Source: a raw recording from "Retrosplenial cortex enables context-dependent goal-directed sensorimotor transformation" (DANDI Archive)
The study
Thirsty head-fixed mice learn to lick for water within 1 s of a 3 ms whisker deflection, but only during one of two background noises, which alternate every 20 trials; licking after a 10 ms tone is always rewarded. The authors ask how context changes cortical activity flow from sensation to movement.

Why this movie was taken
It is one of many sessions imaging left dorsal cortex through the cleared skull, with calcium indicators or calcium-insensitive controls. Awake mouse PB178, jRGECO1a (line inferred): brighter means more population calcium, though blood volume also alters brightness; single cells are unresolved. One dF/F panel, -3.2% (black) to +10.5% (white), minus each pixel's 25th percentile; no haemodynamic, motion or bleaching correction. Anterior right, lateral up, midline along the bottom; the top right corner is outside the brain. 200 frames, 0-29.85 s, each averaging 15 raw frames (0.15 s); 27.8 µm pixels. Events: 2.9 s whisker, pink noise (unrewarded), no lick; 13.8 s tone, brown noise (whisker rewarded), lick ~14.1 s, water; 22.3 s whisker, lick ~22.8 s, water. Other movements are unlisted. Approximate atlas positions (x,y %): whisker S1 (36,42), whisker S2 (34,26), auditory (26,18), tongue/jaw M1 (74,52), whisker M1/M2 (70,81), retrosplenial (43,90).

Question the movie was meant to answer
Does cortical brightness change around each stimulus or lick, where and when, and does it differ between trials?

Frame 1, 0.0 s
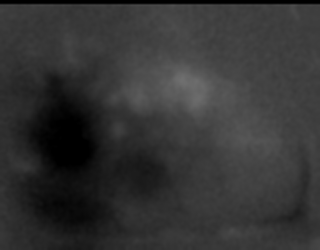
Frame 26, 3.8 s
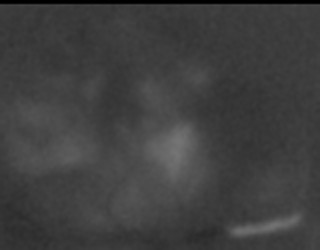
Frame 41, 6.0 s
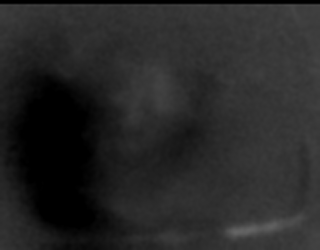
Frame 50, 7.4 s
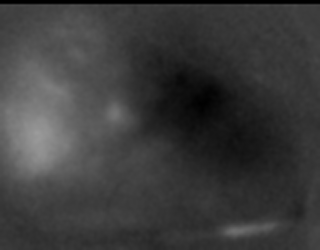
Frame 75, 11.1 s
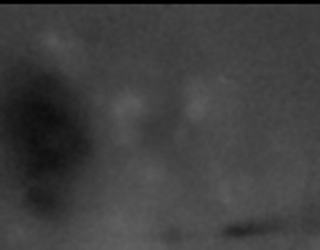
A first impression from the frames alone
Deep silences strike one cortical territory at a time, so awake cortex may enter quiet states as a mosaic of regions. Frames: calcium falls to or near the display floor in at least three different territories. Posterior cortex does so as a similar oval at 1.7, 6.0, 10.9 and 19.5 s. Frontolateral cortex does so at 5.1 s. The medial edge of whisker S1 plus probable limb cortex does so at 28.1 s, while visual cortex and mouth cortex stay active. Each dip has a fairly sharp border, and most of the remaining cortex stays near baseline. Knowledge: local off-periods and spindle-like or 3-6 Hz membrane oscillations occur in quiet wakefulness, and microsleeps are usually more global. Inference: thalamocortical modules may drop out independently, which would strongly set the starting state for each trial. The earlier summary stresses visual cycling and does not treat the 5.1 and 28.1 s events as the same kind of event in other modules.

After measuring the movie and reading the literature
Resting mouse cortex dims region by region
In five calcium recordings from four awake mice, separate cortical regions sometimes dimmed briefly below their usual level while others did not (one region in 119 of 162 dip frames), but in the other 43 frames two or three regions dimmed together, and whether neurons really fell silent was not tested.

What is missing comes first: no spikes, blood correction, movement or pupil data, or unclipped 100 Hz frames were available. The dimming is seen; its cause, and the word 'silence', are untested.

Between behavioural events this cortex does not rest evenly. A posterior, probably visual, oval repeatedly drops to the display floor. At 7.2-7.4 s mouth and frontal cortex dip while posterior cortex brightens; at 28 s medial whisker S1 and limb cortex dip while posterior and frontal cortex stay above zero. The reader's observation stands, with two corrections: the 5 s event covers 39-59% of the cortex, and the borders are graded.

Regional dips occur in 5 of 5 calcium movies from 4 mice, with all three territory groups well represented in 4 of 5; PB174 is almost posterior only. One group dips alone in 119 of 162 dip frames; two or three dip together in 43. The single tdTomato clip dims broadly with vessels visible, and its regions correlate at 0.89 against 0.53-0.66. Blood alone is thus a poor account of the local ovals. But one control is thin, the shared signal explains 66-77% of variance in calcium clips against 83% in the control, control steps reach 2.8%, and the sub-threshold pixel count did not separate the groups.

Do modules drop out independently? Joint dips exceed chance in 3 of 5 calcium movies, though none survives correction for five tests and the control shows an excess too. Some dips pass between territories or become nearly cortex-wide, and in PB185 vessels darken at the same time. So strict 'one at a time' fails, while independence is weakened and not refuted.

My reading, about 65% likely for these clips, is regionally structured troughs of ordinary quiet-wake activity, some perhaps following active bouts. Power lies mostly below 1 Hz in the main posterior trace; a 3-6 Hz origin cannot be tested after averaging. Percentile subtraction and clipping may exaggerate depth and edges, but do not readily make regions move in opposite directions.

The passages read of the source paper analyse early evoked flow and pre-stimulus correlations, not these events. The nearest opened paper, PMC5401891, already states that slow waves in resting wakefulness can be local and form a continuum with global ones; PMC10015011, PMC12894671 and PMC6510533 support local patterns, whereas PMC7758730 stresses global state changes. What remains new is a descriptive list of recurring dip territories in task-performing mice.

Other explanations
Not mutually exclusive.
1. Haemodynamics or movement artefact alone for the local dips: about 0.08. For: no correction; the one control dips to its floor near 12.5-13.1 s. Against: that dip is cortex-wide with vessels marked; the local dips are ovals that do not trace vessels. Only one control clip. Wide dips such as PB185 frames 53-62, with dark vessels, probably contain a blood component.
2. Undershoot or return to rest after an activity bout: about 0.35 as a contributor. For, by eye on traces: dips after bouts near 19 s (main), 3 and 8.5 s (PB178 second session), 14.5 s (PB185). Against: posterior dips at 0-7 and 11 s follow no large bout. No bout-locked statistic was run and movements are unlisted.
3. Truly independent regional off-periods (the reader's strong form): about 0.12. For: 119 of 162 dip frames are single. Against: excess joint dips in 3 of 5 movies, with the weaknesses stated above, and dips that pass between territories.
4. Microsleep or drowsiness: about 0.15, untested; licks at 14.1 and 22.8 s show responding in the same clip.
5. Epileptiform events with suppression: about 0.05. A bright focal spot sits inside some dips (main frame 35; PB185 frames 56-57); no recording here tests this.
6. Optogenetic inhibition: unlikely; session_type is wf_session for the main file.

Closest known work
NEAREST: PMC5401891 (passages opened; Shimaoka 2017, voltage imaging). It already says slow waves alternate silent and active phases, occur in resting wakefulness, may be locally restricted while neighbours differ, and form a local-to-global continuum (partly citing earlier work). Differs: its data are recovery from anaesthesia and events over at least 50% of cortex. Left as new: only a descriptive set of awake, task-session dip territories in 5 clips.
PMC10015011 (passages opened): awake cortex-wide voltage imaging has more local wave patterns than anaesthesia; phase-based, no dip catalogue.
PMC7758730 (passages opened): widefield calcium in task mice; 3-6 Hz fluctuations reflect local spiking and change mainly globally with engagement. Power rather than event maps; speaks against region-independent states.
PMC12894671 (passages opened): about 5 Hz bouts shared by visual and retrosplenial cortex in awake mice; resembles posterior plus RSC dips, but voltage and not frontal or somatosensory.
PMC6510533 (passages opened): ongoing bilateral fluctuations are local to individual areas.
PMC12632314 (passages opened): cites spontaneous local-sleep OFF periods in awake rodents; its own are induced. Vyazovskiy 2011 (PMC3085007) could not be opened; known only via PMC12632314 and the abstract of PMC5593855 (not opened).

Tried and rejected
Strict 'one territory at a time': rejected as a rule; 43 of 162 dip frames are joint and frame 34 covers 59% of the mask.
Sub-threshold pixel fraction did not separate control (0.029) from calcium movies (0.007-0.051); I then used spatial correlation and dip-conditioned profiles, a choice made after seeing that result.
PB174's first dip list was swamped by its black border, later masked.
A 2-3.3 Hz peak was not found: posterior power in the main clip was 0.68 at 0.3-1 Hz vs 0.09. This fits slow fluctuations better than a fast rhythm, but 3-6 Hz is largely beyond the 3.33 Hz limit and could alias.
PROCESSING: percentile subtraction sets what counts as below rest; clipping flattens dark centres and may sharpen their apparent edges; 0.15 s averaging hides or aliases fast rhythms; 30 s excerpts give few events. None of these readily makes regions move in opposite directions in one frame, but the sense of 'deep silence' could be a display effect.
Not run: threshold sweep, event-level (not frame-level) null, bout-locked average, comparison with atlas borders, dip-versus-trial outcome.

